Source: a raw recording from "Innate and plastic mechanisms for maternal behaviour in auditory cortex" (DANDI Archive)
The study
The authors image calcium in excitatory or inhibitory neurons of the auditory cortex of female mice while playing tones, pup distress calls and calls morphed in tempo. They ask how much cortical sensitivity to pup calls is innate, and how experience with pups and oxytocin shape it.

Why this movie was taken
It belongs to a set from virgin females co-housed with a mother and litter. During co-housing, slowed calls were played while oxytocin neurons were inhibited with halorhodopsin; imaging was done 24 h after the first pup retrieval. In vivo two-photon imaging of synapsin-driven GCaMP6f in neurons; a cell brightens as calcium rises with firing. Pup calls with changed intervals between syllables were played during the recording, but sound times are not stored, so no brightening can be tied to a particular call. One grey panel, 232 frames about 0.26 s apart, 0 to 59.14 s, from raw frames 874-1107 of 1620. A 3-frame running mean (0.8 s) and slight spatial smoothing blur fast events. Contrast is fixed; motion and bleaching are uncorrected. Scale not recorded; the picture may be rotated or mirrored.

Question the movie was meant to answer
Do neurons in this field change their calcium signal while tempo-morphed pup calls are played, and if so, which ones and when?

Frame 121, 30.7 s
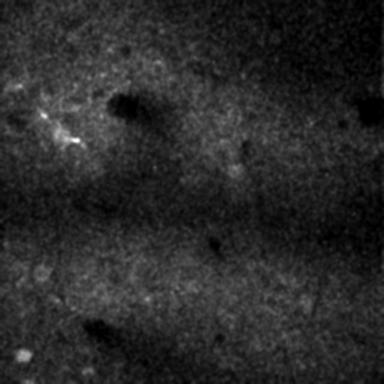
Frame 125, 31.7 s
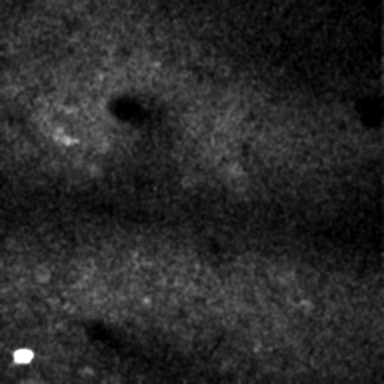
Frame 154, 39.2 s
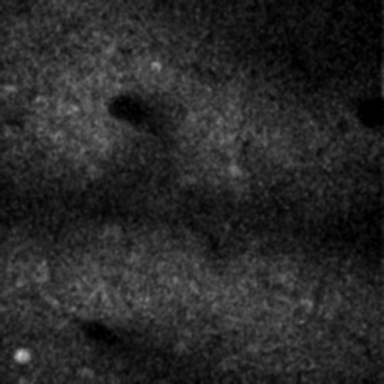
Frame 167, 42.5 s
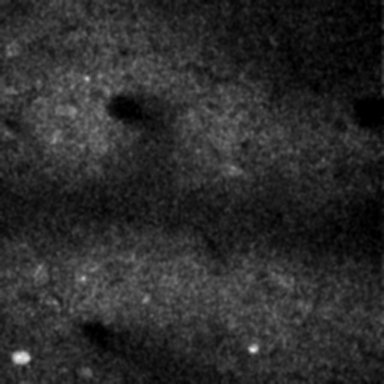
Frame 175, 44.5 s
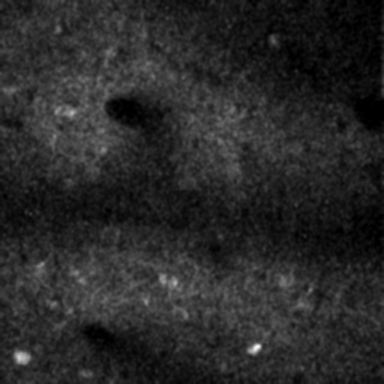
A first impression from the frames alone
Branch and edge neuron activate as a pair twice, with the branch starting first. Seen: the branch brightens at 30.0-30.7 s and the edge neuron steps to saturation at 30.7-31.5 s. The branch grows again from 48.1 s (peak near 50.4 s) and the edge neuron steps up at 49.2-50.2 s. Neuropil stays near rest both times. The notes treat these as separate single-cell events. These are the branch's only two strong events and the edge neuron's two clearest steps, and they fall together about 19 s apart. Inference: shared input to a sparse pair, a recurring sequence, a sound-locked response, or two parts of one cell joined outside the plane. Two repeats could be chance, and the 3-frame averaging makes the lag imprecise.

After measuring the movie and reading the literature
Two neurons paired twice, but not consistently
In one minute of imaging, two mouse auditory-cortex neurons lit up one after the other twice, but in two other recordings of the same field the second cell stayed level, fell or rose only slightly at 6 of the first cell's 8 strong events, so they are not a reliable pair, though a weak link cannot be excluded.

The decisive test, aligning events to sound times across all raw frames, cannot be run: sound times are absent and only excerpts are available. What could be tested is whether the same two cells pair in other recordings of the field. They do not do so consistently.

The events themselves are real. A branch beside a vessel reaches half-rise at 30.21 and 48.90 s and a very active neuron at the field's edge at 31.23 and 49.66 s, lags of 1.02 and 0.77 s. They are the branch's 2 strong events and the edge neuron's 2 largest of 6 steps. Neuropil is nearly flat and there is no large displacement. Three-frame averaging softens the lag but cannot make the order; the short excerpt can make two coincidences look like a rule.

Two other recordings of this mouse show the same vessels and edge neuron and, where the branch lay, a cell body with a process. The 'branch' is therefore a slice through a second neuron. Two spots on that neuron correlate at 0.79-0.86, while it and the edge neuron reach only 0.06-0.35, so one joined cell is very unlikely.

In those recordings the edge neuron made a large step at 2 of 8 strong branch-cell events; at the other 6 it was level, fell or rose slightly. One of the two came during tissue drift and a neuropil rise. It also stepped up alone many times. No pooled test on the independent movies is significant: p=0.42 for following onsets and 0.10, 0.087, 0.10 and 0.26 for large steps, mean step, correlation and overlap.

Evidence against my reading must be stated. Adding the original clip makes the mean step (p=0.005), large steps (4 of 10 versus 0.63 expected, p=0.003) and correlation (p=0.018) significant, and rec_15981236 alone correlates (p=0.025). The pair was chosen from that clip because it matched. With random timing, some two-event cell is fully matched in 67-89% of simulated fields, or 23-29% if lags must agree. So selection explains much, but not certainly all.

I infer mostly independent cells with coincidence (about 62%); weak occasional shared drive stays open (about 35%). Cause is untested, and the claim covers this one pair only.

The record describes tuning to call tempo and no pair timing; the paper was not openable. Correlated pairs in mouse auditory cortex, some not locked to sound, are already described (PMC8354639); nothing beyond that is established here.

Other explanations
1. Weak or occasional shared drive: common input, arousal, or response to the same sound (about 35%). For: the pooled results above, plus a close coincidence at 4.1 s in rec_15981237. Against: 6 of 8 independent events lack a large edge step; the late rec_15981236 coincidence occurs during drift (frames 196 onward) and a neuropil rise (r 0.55 and 0.59). Sound locking could not be tested: sound times are missing. A search for a common period found nothing (p at least 0.49), but it has few onsets and no positive control. Different sounds were played in rec_15981236.
2. Fixed branch-first sequence or direct connection (about 2%). Against: lags to nearest edge onset are +1.02, +0.77 s (main), +0.26 s (rec_15981237), and +1.02, -1.28, -1.02 s (rec_15981236, last two within one continuous burst); a lag near 1 s far exceeds synaptic delay (established knowledge).
3. One cell joined out of plane (below 1%). Against: two somata, mostly independent activity. Positive control: two spots on the branch cell correlate at 0.79-0.86 in all three movies, while branch and edge reach 0.06-0.35.
4. Motion, focus or averaging artefact (about 1%). Against: small shifts, flat neuropil, onsets 3-4 frames apart.

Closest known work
Nearest: PMC8354639 (opened in part), signal and noise correlations from two-photon imaging of mouse auditory cortex. Same: neuron pairs, including highly correlated pairs not locked to sound; it warns that calcium blur biases correlations. Differs: known stimulus times and many pairs. Left as new: nothing established, only an anecdote about one pair.
PMC7459331 (opened in part): sparse (about 5-7%) high-calcium or bursting layer 2/3 cells after sound training. Same: a few very active cells; differs: trained, sound-locked, no pair order.
PMC8387235 (opened in part): co-housing raises auditory-cortex pup-call responses. Same paradigm; differs: tetrodes and photometry, no pair timing.
PMC3689151 (abstract only): repeating spike sequences in hippocampal slices, at millisecond precision.
PMC6737089 and PMC10372447 (abstracts only): coordinated population activity in auditory cortex.

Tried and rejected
- First registration call failed on an unsupported argument; replaced with a custom Fourier registration.
- Folding onsets to find a hidden sound cycle: best periods 9.92, 9.47 and 9.47 s for branch, edge and both, all p at least 0.49.
- 40-spot scan of the main movie: 15 of 749 distant pairs had two or more coincidences; several are this same pair from duplicate spots, and spot (158,65) also matched both events.
- Positive control: trace correlation detects a known same-cell pair (r 0.79-0.86, p<0.01). The sustained-step measure does not detect the branch cell's own thin process well (0.09 and 0.10 of range in the main movie), so it can miss brief signals; it did detect the slow edge-neuron steps (0.81, 0.84).
- Fixed-mask branch traces give the same branch-edge correlations (0.31, 0.06, 0.31).
- Other-animal movies opened, not analysed.

